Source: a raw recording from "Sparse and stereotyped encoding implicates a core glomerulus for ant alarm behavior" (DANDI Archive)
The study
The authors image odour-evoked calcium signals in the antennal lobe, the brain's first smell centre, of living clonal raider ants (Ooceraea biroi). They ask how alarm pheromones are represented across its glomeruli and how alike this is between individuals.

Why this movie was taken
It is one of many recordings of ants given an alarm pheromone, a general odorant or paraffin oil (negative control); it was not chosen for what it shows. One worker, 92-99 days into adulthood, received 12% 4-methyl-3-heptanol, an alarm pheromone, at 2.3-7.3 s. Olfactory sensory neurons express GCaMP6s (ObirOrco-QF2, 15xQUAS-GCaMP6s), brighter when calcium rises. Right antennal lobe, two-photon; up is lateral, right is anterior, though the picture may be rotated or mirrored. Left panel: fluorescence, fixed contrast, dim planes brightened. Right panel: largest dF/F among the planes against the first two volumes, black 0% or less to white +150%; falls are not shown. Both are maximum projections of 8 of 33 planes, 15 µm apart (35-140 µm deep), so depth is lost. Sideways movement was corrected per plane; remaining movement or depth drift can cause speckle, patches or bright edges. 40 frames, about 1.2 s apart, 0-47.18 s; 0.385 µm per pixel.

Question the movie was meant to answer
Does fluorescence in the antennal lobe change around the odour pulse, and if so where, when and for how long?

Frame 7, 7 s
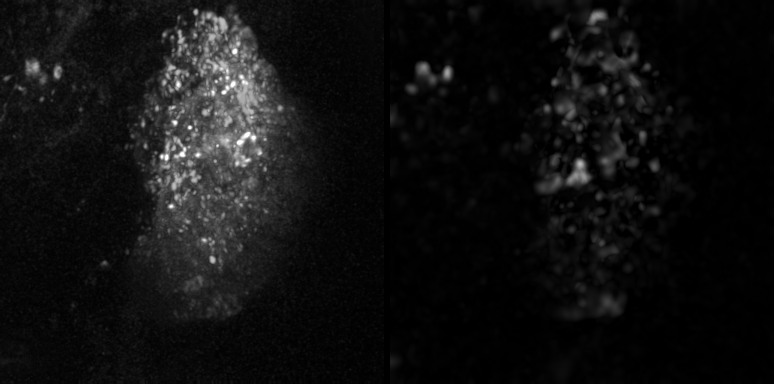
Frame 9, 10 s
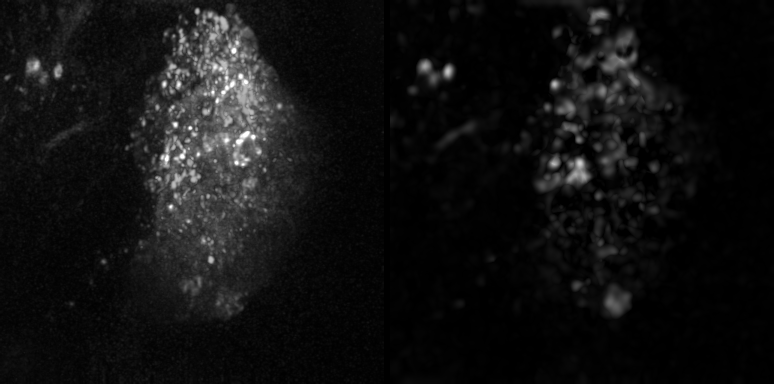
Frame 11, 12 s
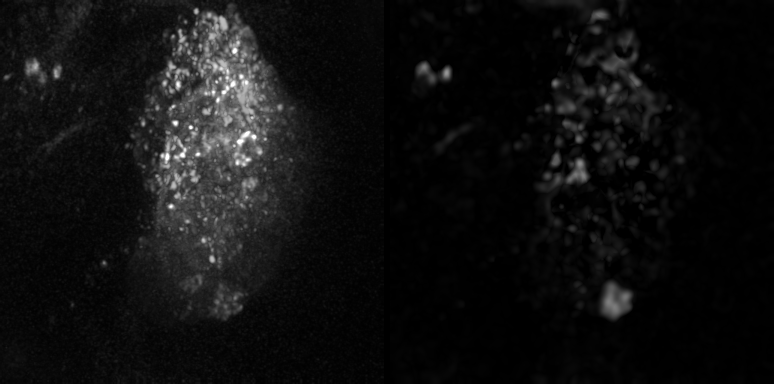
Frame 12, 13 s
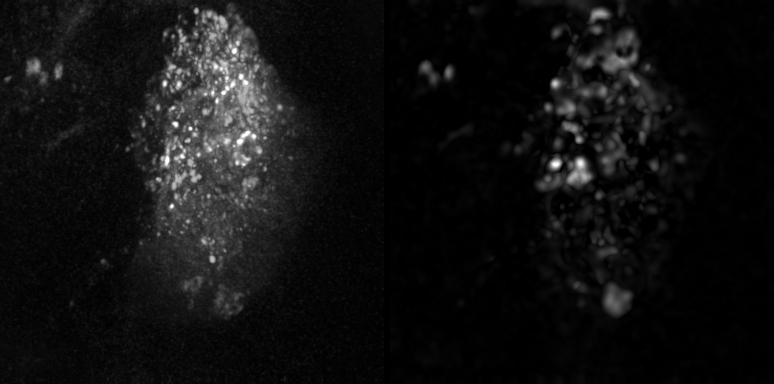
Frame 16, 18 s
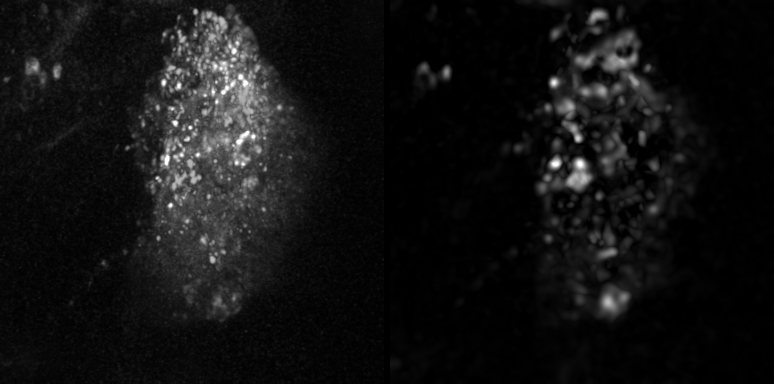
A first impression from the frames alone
One glomerulus carries a late alarm-pheromone signal that far outlasts the pulse. Seen: a faint edge band at 6-7 s becomes a smooth glomerulus-sized patch at 8 s, is strongest at 12-18 s, is still present at 24, 27, 31 and 33 s, and is near rest by 36 s. The ring of terminals beside it barely rises. The patch survives at 24 and 31 s, when most of the lobe's other signal collapses, so a simple plane change does not explain it. Known: GCaMP6s clears within about a second or so once firing stops. Inference: the sensory axons probably keep firing, because pheromone lingers at the antenna, because the receptors stay active, or because the neurons have a slow after-discharge. Which of these applies is not explained, and a tens-of-seconds input signal would matter for how long an alarm state lasts.

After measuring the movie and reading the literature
Alcohol-tuned alarm glomerulus responds late and long
In an ant's smell centre, one patch at the inner edge brightens around or after the end of a five-second puff of an alarm alcohol in 4 of 4 recordings from three ants and is still raised some 15-25 seconds after the puff in 3 of 4, but lingering odour was not measured and the patch fits an alcohol-responding alarm glomerulus that is already described.

Tests that could not be run come first. No paraffin oil movie, vapour trace, spike recording or full 33-plane volume was available, so the cause of the long signal is untested.

Ants carry alarm in a two-part scent, a ketone and an alcohol, and the clonal raider ant reads it with few of its roughly 500 glomeruli. The first reader saw one glomerulus at the medial end of the lobe brighten late and long after a 5 s puff of the alcohol.

The patch is real. It is glomerulus-sized and visible in both panels. Against its surround it begins to rise at 6-7 s, reaches +80% at 8.5 s, peaks near 17 s and halves by 23-27 s. Could maximum projection or depth drift make it? The rise, no: comparing frames whose surrounding texture matches, it is higher in 11 of 11 frames, and no disc of 300 rises as much. The tail at 24-33 s also survives, 8 of 8 frames. Beyond about 34 s it cannot be told from drift, and flicker makes the exact peak unreliable.

It repeats. The late rise is in 4 of 4 alcohol movies from three ants, at the same relative place, with half-rise at 8.5-9.7 s. The raised tail is in 3 of 4; in one other ant (rec_15999657) it is nearly gone by 24-33 s. In the same ant given strong ketone, 0 of 1, the registered site stays flat while other glomeruli light up. A second ketone movie, from another ant, was unclear.

This tuning matches a glomerulus the authors have named: PGa, 'panic glomerulus, alcohol', which responds to the alcohol and not the ketone. The identity is inferred. The source paper was not open; the nearest paper opened, PMC11265976, says its Figure 3C plots this glomerulus over time, with the 90-day ants included. What is left as new is a measured delay and tail at 12%.

The slow course is less special than it looked. In the same ant's ketone movie another glomerulus lasts from about 7 to 40 s. The authors' analysis takes frames 1-5 as baseline, expects peaks at frames 9-14 and integrates to frame 40, so late, long signals are normal here. Slow passage and clearing of odour through vial and tubing could explain this (inference). Continued sensory firing, driven by lingering odour or by the neurons, is plausible because the plateau exceeds what GCaMP6s alone should give (established knowledge), and prolonged axon signals are known in flies.

The observation stands and is alcohol-specific as far as one same-ant control shows. After-discharge that sustains alarm is untested, and 'one glomerulus' is wrong for long duration as such. Measuring vapour at the antenna would decide it.

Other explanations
1. Movement, depth drift or display processing alone: about 5% for the rise, about 10% for the 24-33 s tail, higher after that. The right panel is a maximum of dF/F over planes that hides falls, so it can make patches; but the rise is also in the left fluorescence panel and in plane-matched frames. Against my reading: flicker is large and by frames 36-40 matched differences are -5 to +8% in three movies; the +17% in rec_15999591 is a dimming surround, since raw brightness is -3%.
2. Active receptors or after-discharge as the main cause: about 25%, untested. Prolonged sensory-axon signals after sharp, PID-checked pulses are known in Drosophila. Nothing here separates this from lingering vapour.
3. GCaMP6s kinetics or calcium buffering alone: about 10%; a plateau to 17-20 s is too long for the reporter alone (established knowledge).
4. Response to air, valve or any odour: about 5%; 0 of 1 with heptanone in the same ant, paraffin oil not tested.
5. A glomerulus other than PGa (such as G1-G4 of PMC11265976): about 30%, identity only.

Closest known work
Nearest, opened: PMC11265976. Same species, line, imaging and odours; PGa responds to heptanol and not heptanone, and time series are plotted. Left as new: only the measured delay and tail at 12% in 3 ants, and no statement on their cause.
PMC9941220 (opened, passages): heptanone and heptanol are the alarm pheromone; no brain imaging.
PMC5960692 (opened, passages): Drosophila sensory axons give on, off and prolonged calcium responses after PID-checked square pulses; most positive responses fall rapidly at offset and reach baseline within the 20 s recording. Other species and odours.
PMC11449909 (abstract opening only): moth pheromone receptor neurons encode stimulus duration and end with sharp pulses.
PMC12758820 (abstract opening only): delivered odour differs from source amount because evaporation and devices vary.

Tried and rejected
Plane change as the cause of the rise: rejected in 4 of 4 movies. The first version tested only the rise; the tail has now been tested and holds in 3 of 4 to about 33 s. In rec_15999657 it does not hold: +5%, raw -15%, 60/300 discs as high. Against the reading too: on the earlier whole-lobe measure 3 of 300 discs matched that movie's patch.
Unregistered same-ant comparison: replaced after finding a 13 px shift; result unchanged. Nearby search in the heptanone movie reached at most +10.5%.
The patch at (266,214) in rec_15992727 (3% heptanone): sits at 0.84 down the lobe rather than 0.94-0.99, 11/300 discs as high, tail 46/300; not matched and not counted.
Decay constants and values after about 34 s were not relied on.

